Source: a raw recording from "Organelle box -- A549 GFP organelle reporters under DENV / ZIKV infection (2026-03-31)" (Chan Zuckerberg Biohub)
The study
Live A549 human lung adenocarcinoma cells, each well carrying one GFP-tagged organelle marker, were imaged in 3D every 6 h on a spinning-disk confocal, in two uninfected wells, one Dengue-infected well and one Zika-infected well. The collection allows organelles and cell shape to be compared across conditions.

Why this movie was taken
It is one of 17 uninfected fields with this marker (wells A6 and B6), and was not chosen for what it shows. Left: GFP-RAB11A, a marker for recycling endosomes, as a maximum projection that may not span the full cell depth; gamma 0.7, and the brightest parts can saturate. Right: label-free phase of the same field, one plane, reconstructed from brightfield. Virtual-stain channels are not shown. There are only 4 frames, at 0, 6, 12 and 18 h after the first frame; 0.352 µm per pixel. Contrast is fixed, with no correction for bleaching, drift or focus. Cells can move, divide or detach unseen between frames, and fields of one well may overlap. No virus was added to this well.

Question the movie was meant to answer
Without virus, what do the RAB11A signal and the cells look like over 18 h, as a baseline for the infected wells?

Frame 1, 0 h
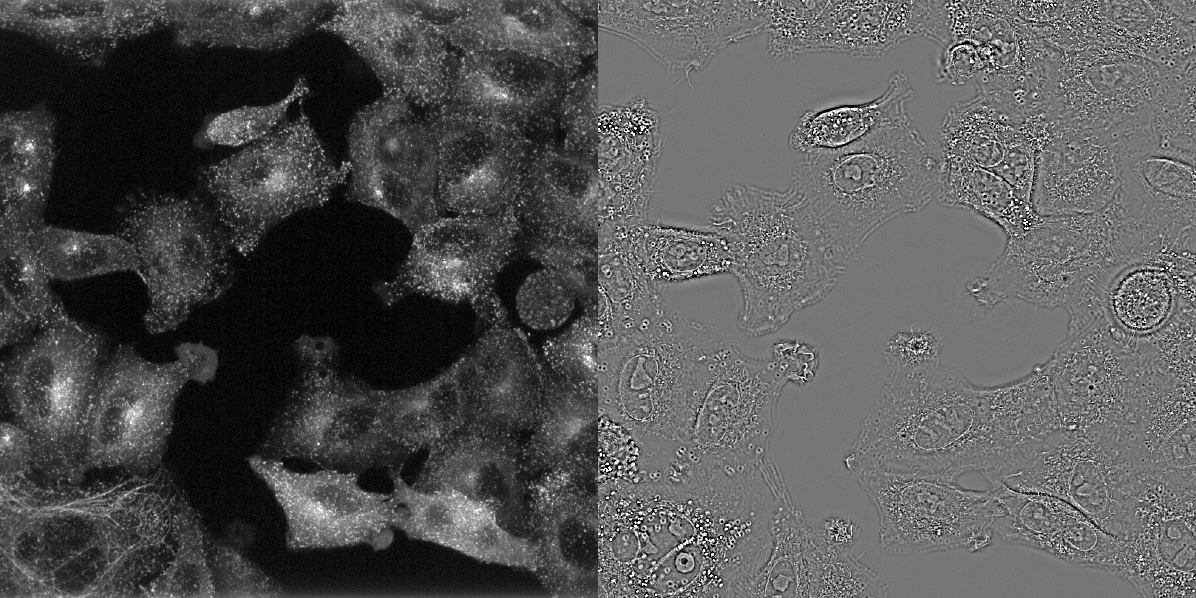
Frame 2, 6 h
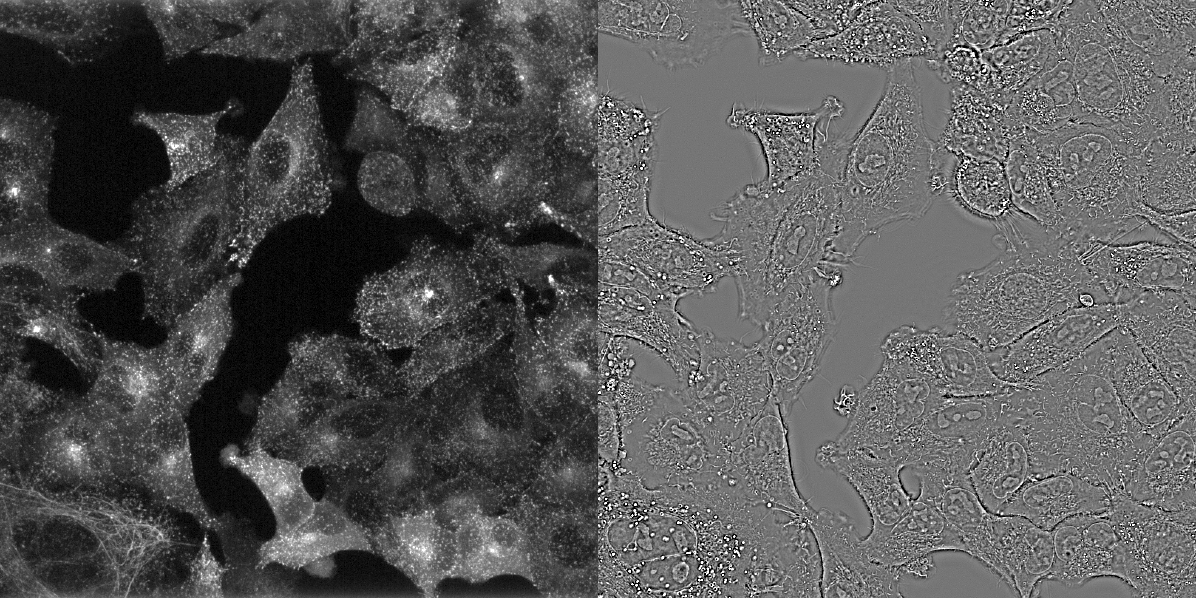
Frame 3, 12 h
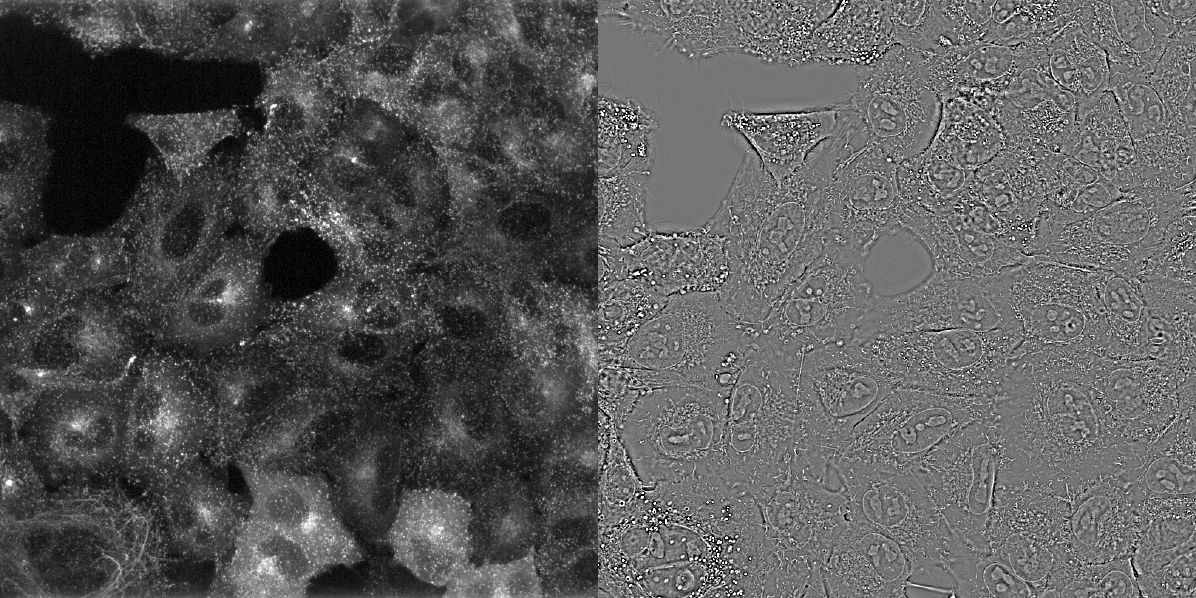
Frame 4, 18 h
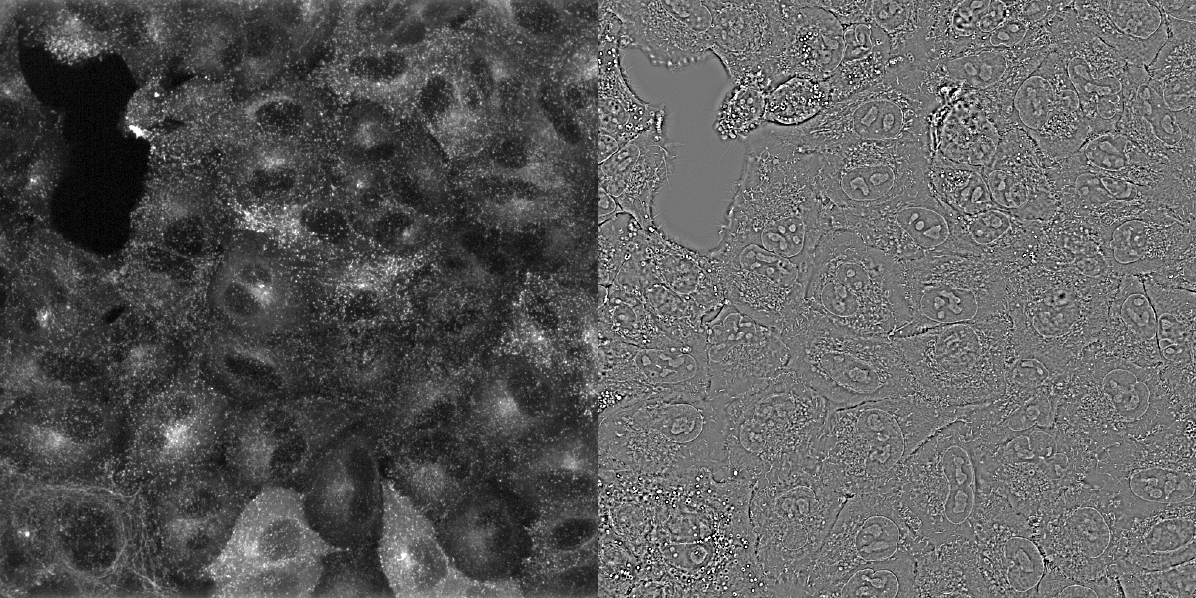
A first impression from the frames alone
A giant multinucleate cell keeps a filamentous RAB11A network for 18 h. The RAB11A signal forms long, curved filaments around the nuclei at all four times, fainter at 18 h, whereas neighbours show puncta. The cell also stays packed with coarse granules in phase. Recycling endosomes can form tubules, and carriers can line up along microtubules, but filaments this long and stable are unlike the rest of the field. Possible causes include stalled scission of recycling tubules, binding of the tag or RAB11A to cytoskeletal bundles, or a changed state in a polyploid, senescent or stressed cell. One cell cannot separate these.

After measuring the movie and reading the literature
Giant lung-cancer cell shows filaments of recycling-endosome tag
In one uninfected, oversized lung-cancer cell, a tag that normally marks dots of recycling membrane also outlines a mesh of long filaments around the nuclei at all four time points over 18 hours; what the filaments are was not tested.

RAB11A normally marks small recycling vesicles and a pericentriolar cluster, and most A549 cells viewed here show that. One cell at the lower-left edge of this uninfected field does more. Its nuclear complex is about 31 by 29 µm, against 20 by 13 µm in one neighbour; it is lobed or split by a seam, and the cell is packed with phase granules. At 4 of 4 time points GFP draws long curved lines that cross, bundle and wrap the nuclei.

What the lines are could not be tested: there is no cytoskeletal label, endogenous stain, untagged control or drug. What is shown is their form. Thirteen hand-picked paths run 17-56 µm; 10 of 13 are more continuous, and 10 of 13 more even, than 95% of random paths in other cells. But only 5 of 13 beat the random range in contrast, and the picks were not blind. The lines rearrange between frames, the cell is not brighter than the rest, and granules are not clearly GFP-positive. "Fainter at 18 h" is not supported by line contrast. A GFP line runs in or near the nuclear seam at 0 and 6 h and weakly at 12 h, close to the drawn seam only at 6 h.

Maximum projection could join puncta from different depths and could put a line over the seam; it is unlikely to make bundled lines in one cell at four times.

The dense network is in 0 of 5 other movies, by eye, since three automatic detectors failed. Two other large or multinucleate cells lack it, so size alone does not suffice. Faint lines appear at one place in well A6 at 6 and 18 h but not clearly at 12 h; a second candidate there may be a cell border. These do not establish a general property.

I favour decoration of a thick perinuclear intermediate-filament array, for this cell only (0.40). That is inference from shape, helped by reports of vimentin in nuclear concavities. Rab11a membrane tubules (0.27), known on WDR44 tubules in HeLa (the nearest paper opened), and microtubule alignment (0.20) remain serious. A stray cell of another line, autofluorescence and actin are less likely. Stalled scission, senescence and stress were not measured.

The record has no paper and does not mention this. Giant A549 cells are known. What is left as new is a single enlarged cell with a GFP-RAB11A mesh over 18 h without virus. It deserves a cheap co-stain, not a wider claim; the literature search covered mainly titles and abstracts.

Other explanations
1. RAB11A-positive membrane tubules, perhaps from slowed scission (0.27). For: RFP-Rab11a found on GFP-WDR44 tubules in HeLa. Against: bundling and mesh look cytoskeletal; puncta persist. Test missing: cargo, fast imaging.

2. Carriers or tag aligned on microtubules (0.20). For: Rab11A endosomes move mainly along microtubules (abstract only). Against: lines more even than random paths through puncta, though projection may exaggerate this; no obvious radiating centre in the frame. Test missing: tubulin, nocodazole.

3. Stray cell of another tagged line, such as SEC61B or TOMM20 (0.05). For: one odd cell. Against: RAB11A-like puncta, ordinary brightness. Those marker movies were not available.

4. Autofluorescence or optical artefact (0.05). For: granule-packed cell, no untagged control. Against: granules not GFP-bright, lines rearrange.

5. Actin fibres (0.03). Phase shows straight fibres near an edge at 0 h; the perinuclear mesh is curved. Test missing: actin label.

Stress, senescence or polyploidy as the cause of the state: not tested; a single cell.

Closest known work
NEAREST OPENED: PMC7199855 (passages): RFP-Rab11a found on GFP-WDR44-positive tubules in transfected HeLa; endogenous WDR44 tubules in five of six lines, WDR44 tubules destabilised by nocodazole. Same: Rab11a can appear on long structures. Differs: WDR44 overexpressed, HeLa, ER-aligned; no giant cell or perinuclear mesh followed for hours in the passages read. Left as new: one A549 giant cell with a GFP-RAB11A mesh sampled over 18 h without virus.

PMC11647624 (opened, passages): vimentin filaments at concavities of misshapen nuclei in MDA-MB-231; TGFβ raises vimentin and its perinuclear accumulation in A549. Same: filaments near a nuclear cleft. Differs: vimentin, no RAB11A.

PMC6199859 (opened, passages): staurosporine makes polyploid, polynucleate giant A549 cells, polynucleate ones not seen in untreated cultures. Same: giant A549. Differs: drug, no RAB11A.

PMC5599730 (not opened): Rab11A vesicles and microtubules, influenza.

PMC8353527 (not opened): LITAF in recycling-tubule scission.

PMC5680169 (not opened): Rab11 at modified tubulated ER in influenza-infected cells.

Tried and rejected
Oriented filter at fixed threshold: found nothing even in the giant cell, so uninformative. Lower threshold with length filter: giant corner 21.7-31.0 per mille against 8.9-14.1 elsewhere, but single windows elsewhere, including ZIKV, scored as high (edges, puncta rows). Percentile line filter: giant corner 202-250 against 166-192 per mille, and not the top window; not discriminating. So no valid automatic count of absence. Granule-GFP overlap: not above null. Fading at 18 h: not supported by contrast. Giant size alone as cause: 0 of 2 other large cells. The earlier idea that the faint u1_8 lines show a general association was narrowed: one candidate coincides with a possible cell border, the other was clear at only 2 of 4 times. Searches found no match in titles or abstracts.

